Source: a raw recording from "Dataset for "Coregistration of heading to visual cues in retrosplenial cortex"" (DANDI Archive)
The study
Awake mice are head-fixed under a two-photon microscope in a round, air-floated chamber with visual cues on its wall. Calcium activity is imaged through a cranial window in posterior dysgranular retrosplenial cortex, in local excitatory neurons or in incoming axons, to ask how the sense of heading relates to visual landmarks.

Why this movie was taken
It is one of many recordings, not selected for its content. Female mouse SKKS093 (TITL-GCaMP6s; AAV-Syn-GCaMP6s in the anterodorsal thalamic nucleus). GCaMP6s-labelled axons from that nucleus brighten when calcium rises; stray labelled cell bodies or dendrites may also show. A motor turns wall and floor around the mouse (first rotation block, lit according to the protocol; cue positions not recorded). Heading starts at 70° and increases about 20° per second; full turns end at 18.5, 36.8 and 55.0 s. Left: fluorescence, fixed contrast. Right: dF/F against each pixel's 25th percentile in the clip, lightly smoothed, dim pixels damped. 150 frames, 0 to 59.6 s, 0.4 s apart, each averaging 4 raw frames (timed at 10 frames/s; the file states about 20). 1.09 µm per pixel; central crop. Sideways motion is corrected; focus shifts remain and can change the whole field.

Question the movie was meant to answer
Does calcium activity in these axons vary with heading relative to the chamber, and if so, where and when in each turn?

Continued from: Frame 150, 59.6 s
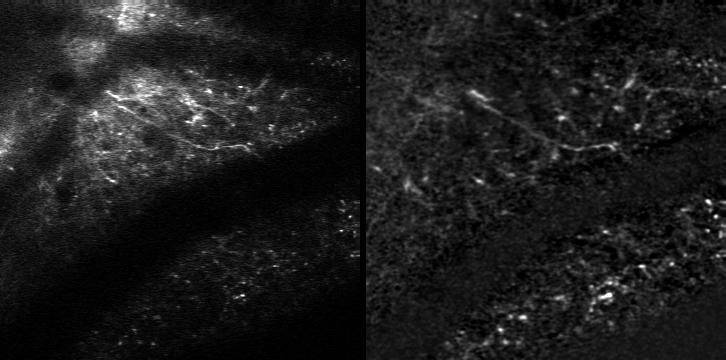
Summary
Anterodorsal thalamic axons carry a compass-like heading signal to retrosplenial cortex, as known from other work. Spikes admit calcium, especially at boutons, and GCaMP6s reports it with a decay of about a second or more. Here the head is fixed while wall and floor turn, so vision, perhaps with touch from the moving floor, must update heading.

Over three turns, long neurites lit up one set after another. Most rose within one to three frames and then dimmed in place with time constants of about 1 to 2 s, as calcium signals should (for example 10.4–13.6, 20.4–24, 28.8–32, 40.8–42.4, 45.6–47.2 and 55.2–57.2 s). The resting texture around them usually stayed stable, so calcium, not focus, probably explains most of these events. Depth did shift at times: an excursion near 5–6 s that had reversed by 8 s, another near 47.6 s, and a lasting change near 50 s. Neuropil across the field rose with some events (10–10.4, 51.6, 53.6 and 55.2 s). Many of the neurites are thick and branched enough to be stray dendrites. Several puncta, probably boutons, stayed bright through 50° or more of turn.

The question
This movie shows clear activity but no demonstrable heading tuning. No structure I could identify brightened at the same heading in all three turns, and activity repeated from turn to turn no better than when the turns were rotated at random. Several neurites did return, in exactly the same place, at other headings: the hooked neurite near 0–60° and 285°, the X-shaped fibre near 185° and 50°, the curved upper-margin process near 100° and 205°, and the steep neurite near 340°, 5°, 45° and 75°. The side-branched neurite came back 35° later (275°, then 310°) and skipped the second turn. One exception is a thin oblique fibre across the large vessel, lit at about 150–160° in the second turn and 145–160° in the third, but not in the first. Three turns are a weak test: planted tuned signals were usually found only when strong. Nor could tuning alone separate cue-driven from compass activity, since cue positions are unknown.

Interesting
1. The steep neurite and the fibre above it rose and fell almost identically through four events (50.4, 51.6, 53.6 and 55.2 s; correlation 0.99, against 0.80 with the fibre that crosses it). I think they are branches of one cell, with fairly high confidence. The forked process, edge process and oblique fibre at 40.8 s matched as closely. Strong common drive could imitate this. Volumetric imaging with a calcium-insensitive red label would test connection.

2. The oblique fibre's return at about 150° may be a heading-linked axon or chance. I favour chance, with low confidence, since many fibres recur and the forked process that fired with it at 40.8 s was silent at 22.8 s. More turns, and moving the cues, would decide.

3. Field-wide brightening accompanied some events at unrelated headings (275°, 5°, 45°, 75°). It may reflect arousal or movement, or partly depth shifts; I am unsure which. Recording running and pupil while tracking depth against a reference stack would test this.

